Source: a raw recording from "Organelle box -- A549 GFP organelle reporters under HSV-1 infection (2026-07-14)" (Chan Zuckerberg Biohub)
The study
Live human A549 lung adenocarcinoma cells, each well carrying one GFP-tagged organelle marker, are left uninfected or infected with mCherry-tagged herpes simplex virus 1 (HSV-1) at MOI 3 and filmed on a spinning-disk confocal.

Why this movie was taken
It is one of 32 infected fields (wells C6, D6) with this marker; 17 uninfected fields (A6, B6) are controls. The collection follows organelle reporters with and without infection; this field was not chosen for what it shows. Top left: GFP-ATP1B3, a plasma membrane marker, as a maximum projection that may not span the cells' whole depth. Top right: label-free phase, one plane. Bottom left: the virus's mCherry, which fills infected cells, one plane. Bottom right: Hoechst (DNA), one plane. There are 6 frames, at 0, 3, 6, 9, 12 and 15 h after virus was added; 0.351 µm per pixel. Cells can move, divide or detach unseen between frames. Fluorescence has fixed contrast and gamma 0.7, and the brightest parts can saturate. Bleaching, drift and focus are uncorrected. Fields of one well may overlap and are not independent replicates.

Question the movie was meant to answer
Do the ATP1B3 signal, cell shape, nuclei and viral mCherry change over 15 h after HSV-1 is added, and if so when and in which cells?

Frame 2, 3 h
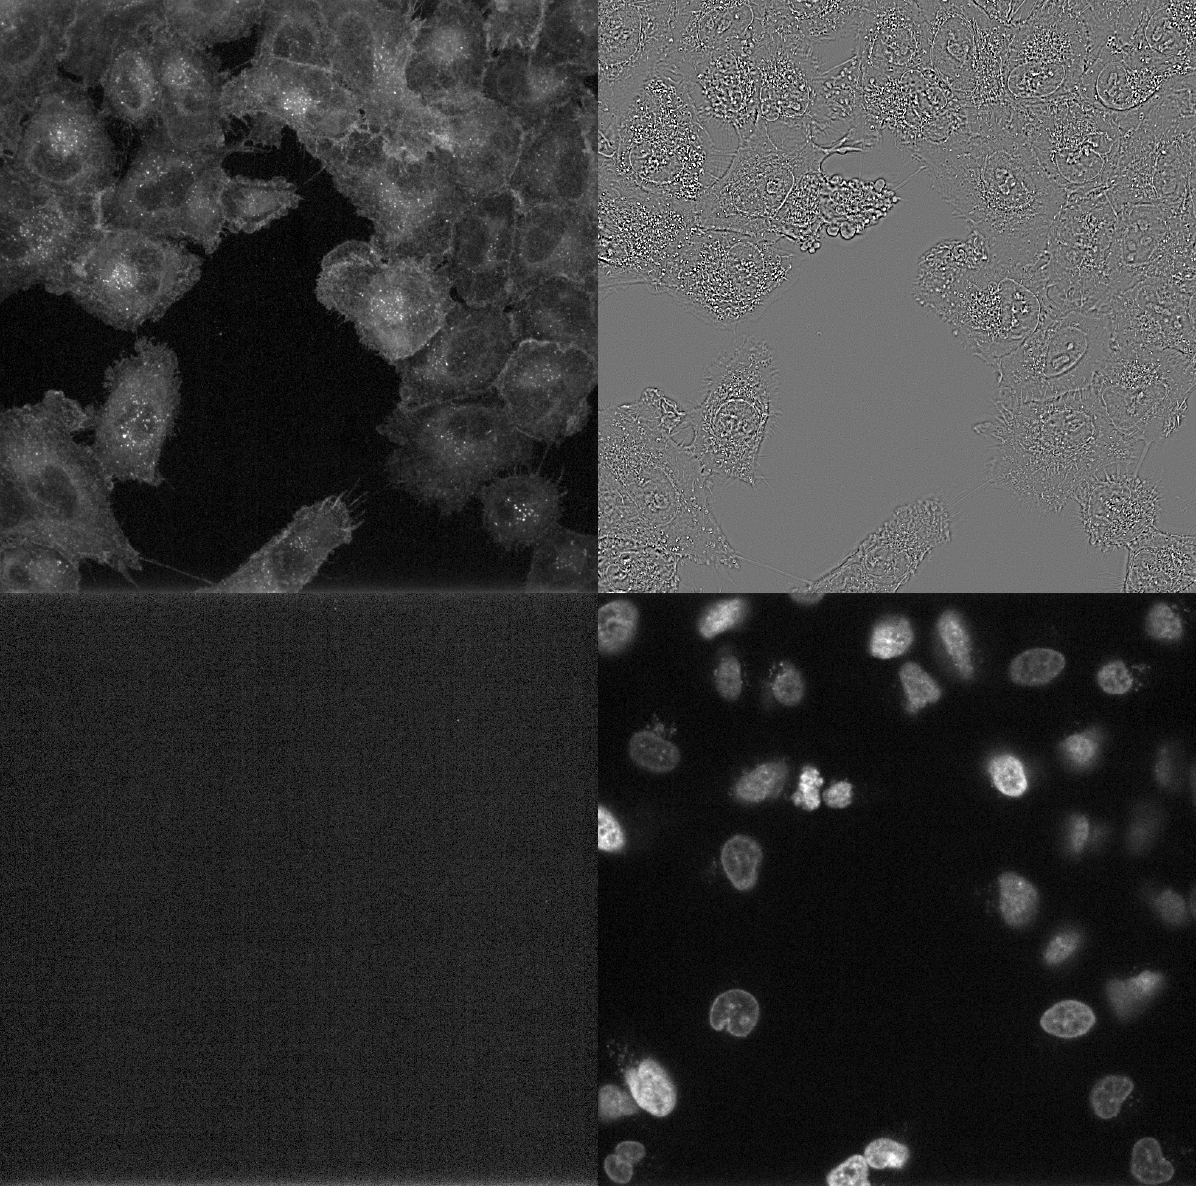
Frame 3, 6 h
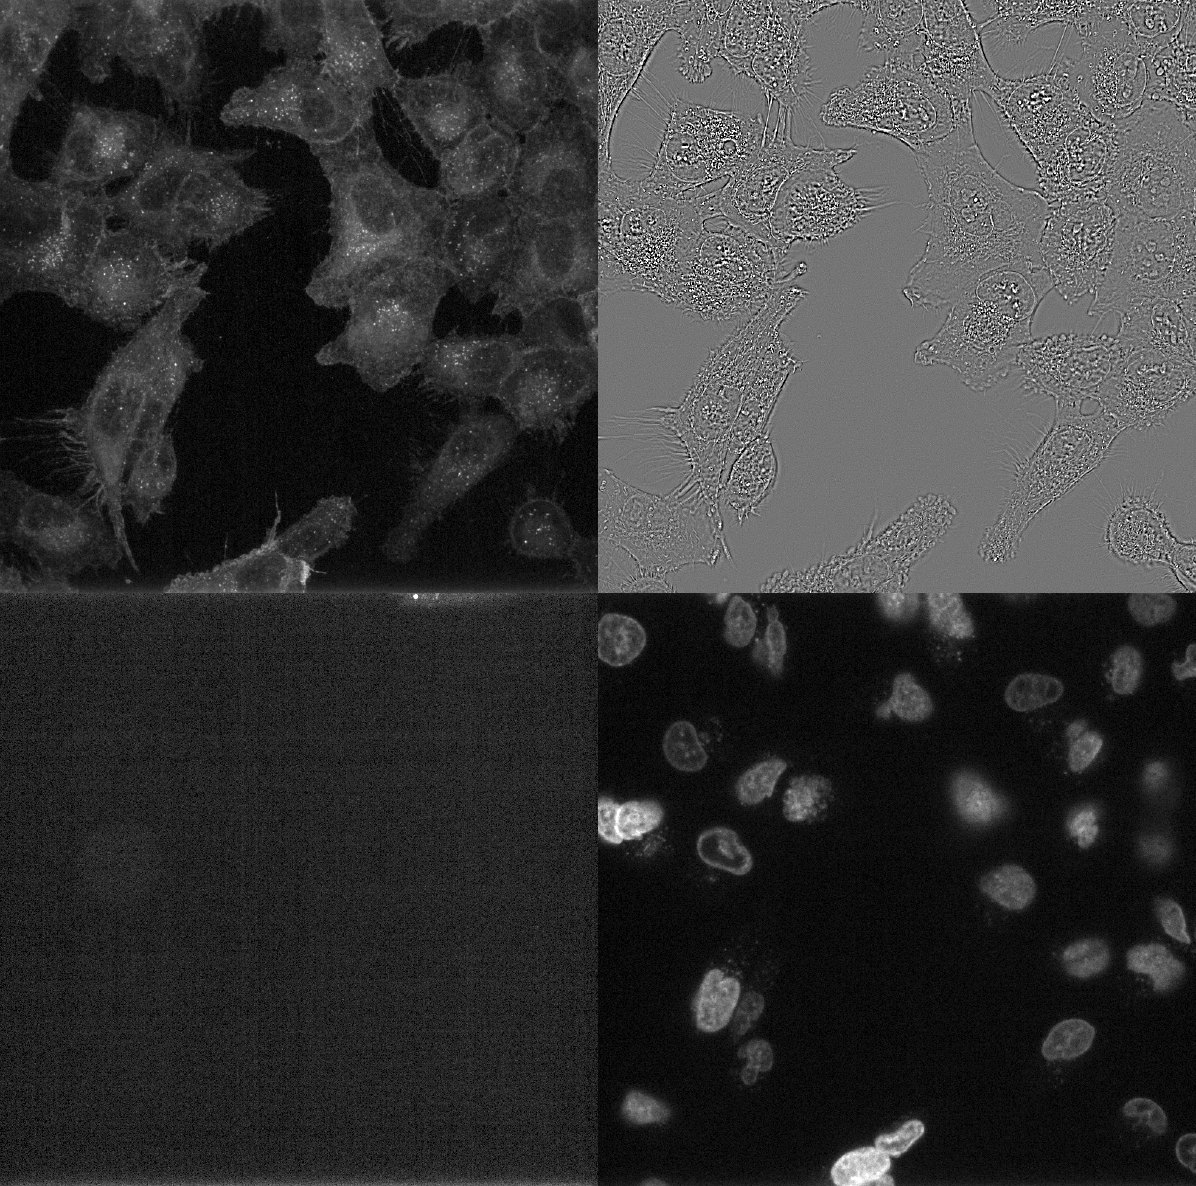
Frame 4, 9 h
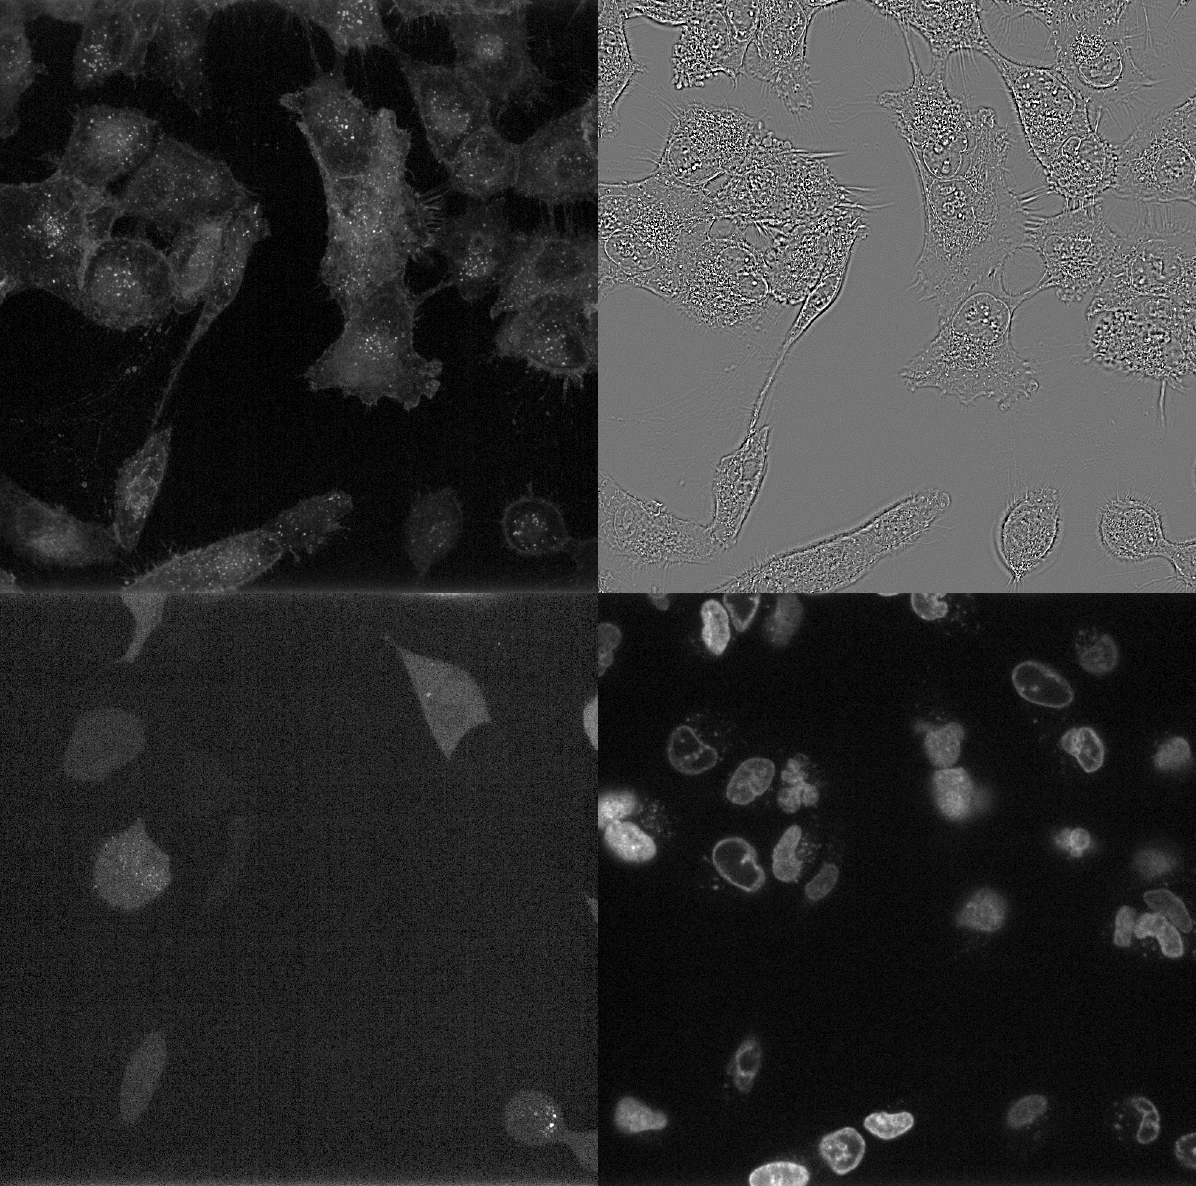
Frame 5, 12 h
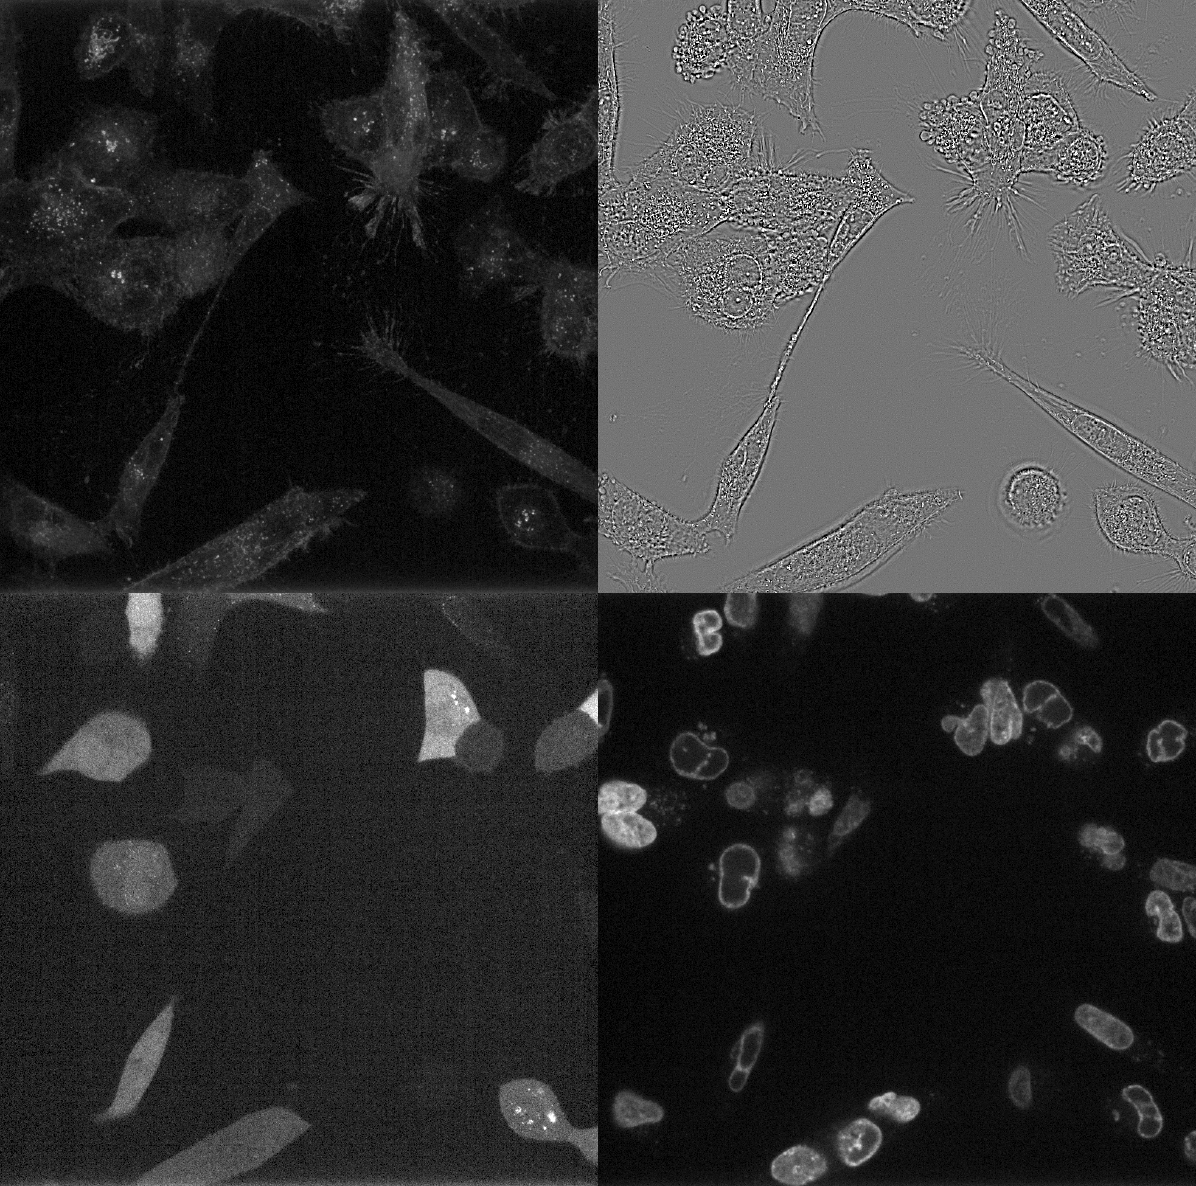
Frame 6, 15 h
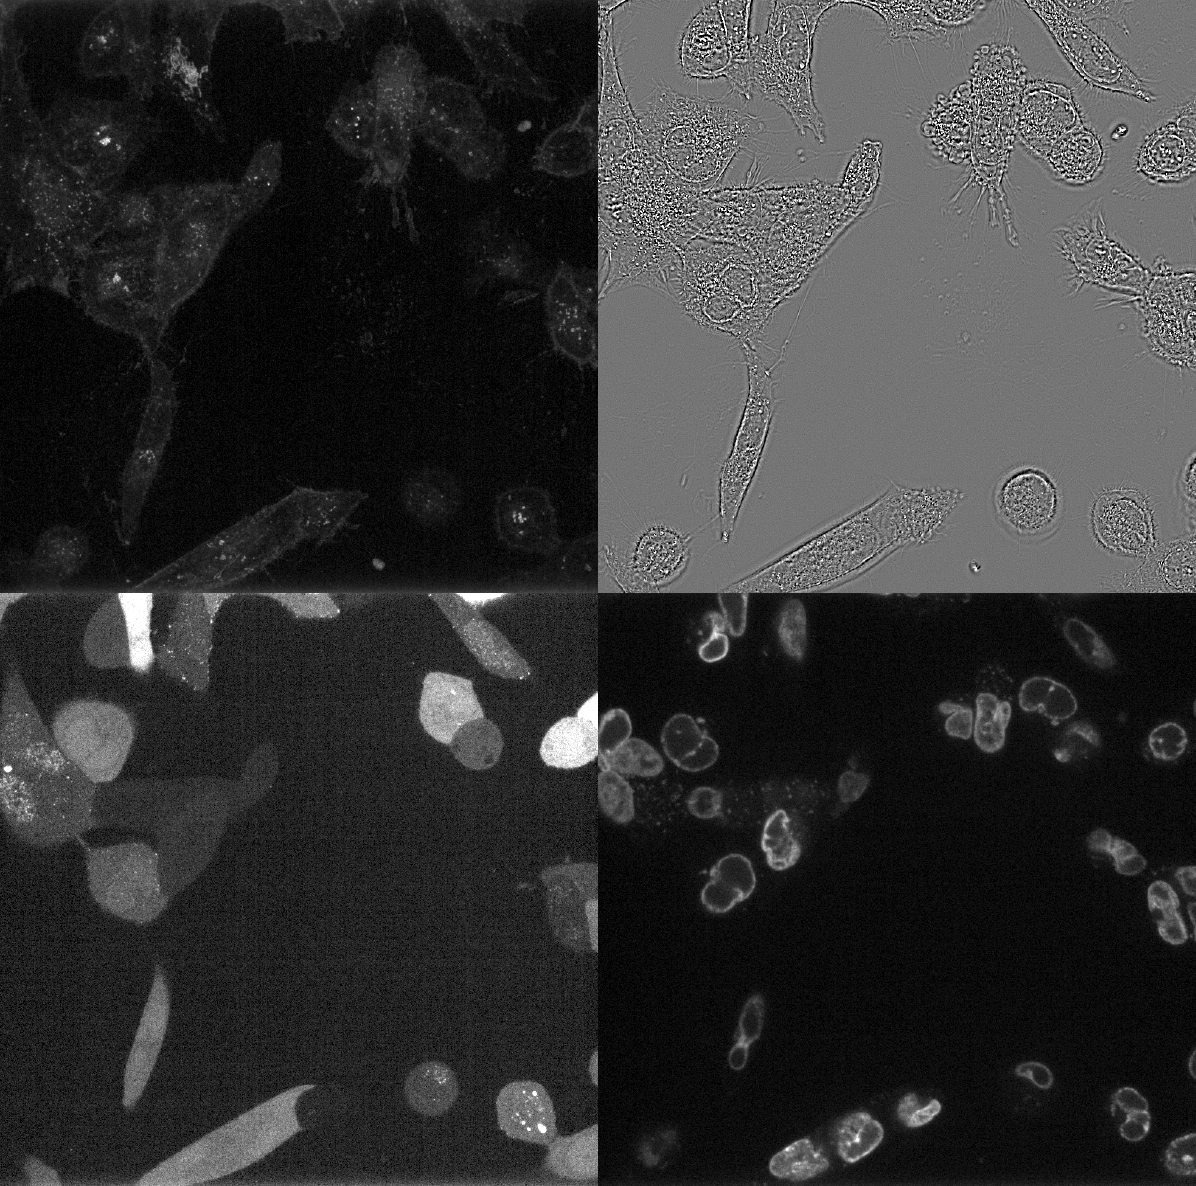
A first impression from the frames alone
ATP1B3 declines across the culture, starting before mCherry and independent of each cell's mCherry level. Seen: the signal is lower at 3 h, under half by 9 h and about a fifth by 15 h, while uninfected fields keep about four-fifths. At 9 and 12 h positive and negative cells are similarly dim. Known: HSV-1 shuts off host mRNA through the tegument protein vhs and viral regulators. Inference: incoming vhs, undetected infection, or a secreted signal to bystanders could act on cells that look negative. A field-wide focus or illumination change must be excluded.

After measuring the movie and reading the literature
Sodium-pump marker fades before viral reporter shows
In three fields of lung cells given herpes simplex virus, a fluorescent sodium-pump subunit had faded in nearly all the cells whose red virus reporter was still invisible at 9 hours, probably because those cells were already infected, although this and the cause were not tested directly.

The cause of this fade is untested: there is no early viral stain, mutant virus, synthesis block or second GFP marker here, and one test that could be run went against my reading.

What is seen. GFP-ATP1B3, a sodium-pump subunit marking the plasma membrane, fades across three infected fields in two wells, to 0.12-0.16 of its starting total by 15 h; three uninfected fields keep 0.77-1.03. The fade includes cells with no visible mCherry: 94 of 112 such cells lie below the control median at 6 h and 81 of 84 at 9 h. Reporter-negative and positive cells are nearly alike, negatives being 1.18 times brighter at 9 h (1.02-1.38) and indistinguishable at 6 and 15 h. So 'independent of mCherry' is approximate.

What is weaker. None of 125 cells is red at 3 h, and field totals are already 0.73-0.81 against 0.95-1.02 in controls. But only 13 of 125 fall below the control 10th percentile, tracked cells overlap with controls, and focus changed between 0 and 3 h. Onset by 6-9 h is firm; onset by 3 h is only suggested.

Could the data form have made it? The GFP is a maximum projection that may miss part of a cell, and Hoechst and mCherry are single planes. Rounding or focus could distort levels, and a cell out of plane could look mCherry-negative. Controls on the same schedule do not fade, and GFP detail sharpens after 3 h, so I think this cannot produce the main decline.

What it probably means. By 15 h, 103 of 124 cells are red, so most earlier negatives were probably infected and waiting to turn red. As a group, negatives carry a raised Hoechst rim from 3 h on. Against this, negatives with normal-looking nuclei are just as dim (9 h: 0.40, n 19, against 0.45, n 63), and Hoechst sharpness changed in infected fields only. Infection not yet reported, or a signal reaching uninfected neighbours, would both fit; I favour the first. Published shutoff begins within 2 h at the RNA level and stops translation where viral protein is barely detectable, so failure to replace the protein is the simplest mechanism. Active removal from the membrane, as HSV-1 pUL56 does to other proteins, is not excluded.

Nearest known. The nearest opened study followed 400 tagged proteins in HSV-1-infected cells (PMC5676043). What remains new is this protein's time course, a further case of known host-protein loss, and published proteomic tables that I could not read may already list it.

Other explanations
(a) Active removal of ATP1B3 by endocytosis or degradation. For: HSV-1 pUL56 removes selected surface proteins (PMC7539533) and neuronal ion channels (PMC13644772); bright puncta hold at 0.31-0.36 from 3 to 15 h in main while diffuse signal falls. Against: searched text gave no ATP1 hit, though data tables were unreadable; total signal is lost, so relocation alone is not enough. About 0.2.
(b) Secreted or contact signal to truly uninfected cells. For: negatives with normal nuclei dim equally, and at 15 h 21 negatives are all dim. Against: most negatives later turn red, few cells should escape at MOI 3. About 0.1.
(c) Bleaching, illumination, focus, or a maximum projection missing signal as cells round up. For: the infected fields' focus changed at 0-3 h and cells thicken; projection may not span them. Against: controls on the same schedule do not fall, GFP gradient rises after 3 h, spread and flat cells dim too by eye. About 0.07 as main cause; could account for much of the 3 h step.
(d) General sickness or medium stress without specific shutoff. About 0.03.

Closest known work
Nearest, PMC5676043 (opened at passages): 400 endogenously YFP-tagged host proteins followed live in single H1299 cells with a CFP-expressing HSV-1. Same: tagged host protein, live cells, reporter lag (5 +/- 1.7 h). Differs: 4 proteins scored as responding, SUMO2 and RPAP3 falling in an ICP0-dependent way; no ATP1 hit. Left as new: the decay course of GFP-ATP1B3 in A549 and its near-equal loss in reporter-negative cells.
PMC7539533 (opened at passages): bulk HSV-1 proteomics and surface profiling; 496 host proteins fall more than 2-fold. No ATP1 hit in the text; tables unread, so ATP1B3 may already be there.
PMC7273502 (opened at passages): plasma membrane proteins among the most strongly downregulated; bulk, no ATP1B3 in passages.
PMC6070287 (opened at passages): translation shutoff before viral protein is detectable; measures synthesis, not loss of a protein.
PMC7925104 (opened at passages): RNA-level shutoff kinetics.
PMC7948757 (opened at passages): infection stage varies widely between cells at MOI 3.
PMC13644772 (opened at passages): pUL56 removes ion channels; no ATP1 hit.
PMC8283768 (search result only): beta-subunit degradation under high CO2, no virus.

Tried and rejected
Phase-texture masks failed in confluent controls. Edge strips in the Hoechst panel made false nuclei in a check, removed from a check on. Automatic tracking over 3 h gaps kept only 10-24 cells per field, so the earlier-onset-loses-faster result in main is not claimed. The lowest mCherry threshold (0.006) is rejected as unreliable: it calls up to 16 cells positive in an uninfected field, where 0.01 calls at most 1 and 0.02 none. A 3 h onset is downgraded because tracks and the 10th-percentile count do not separate from controls. The nuclear index as a per-cell marker of infection is downgraded for the reasons in a check. Some 15 h 'negatives' are out-of-focus or wrongly placed nuclei (a check tiles).

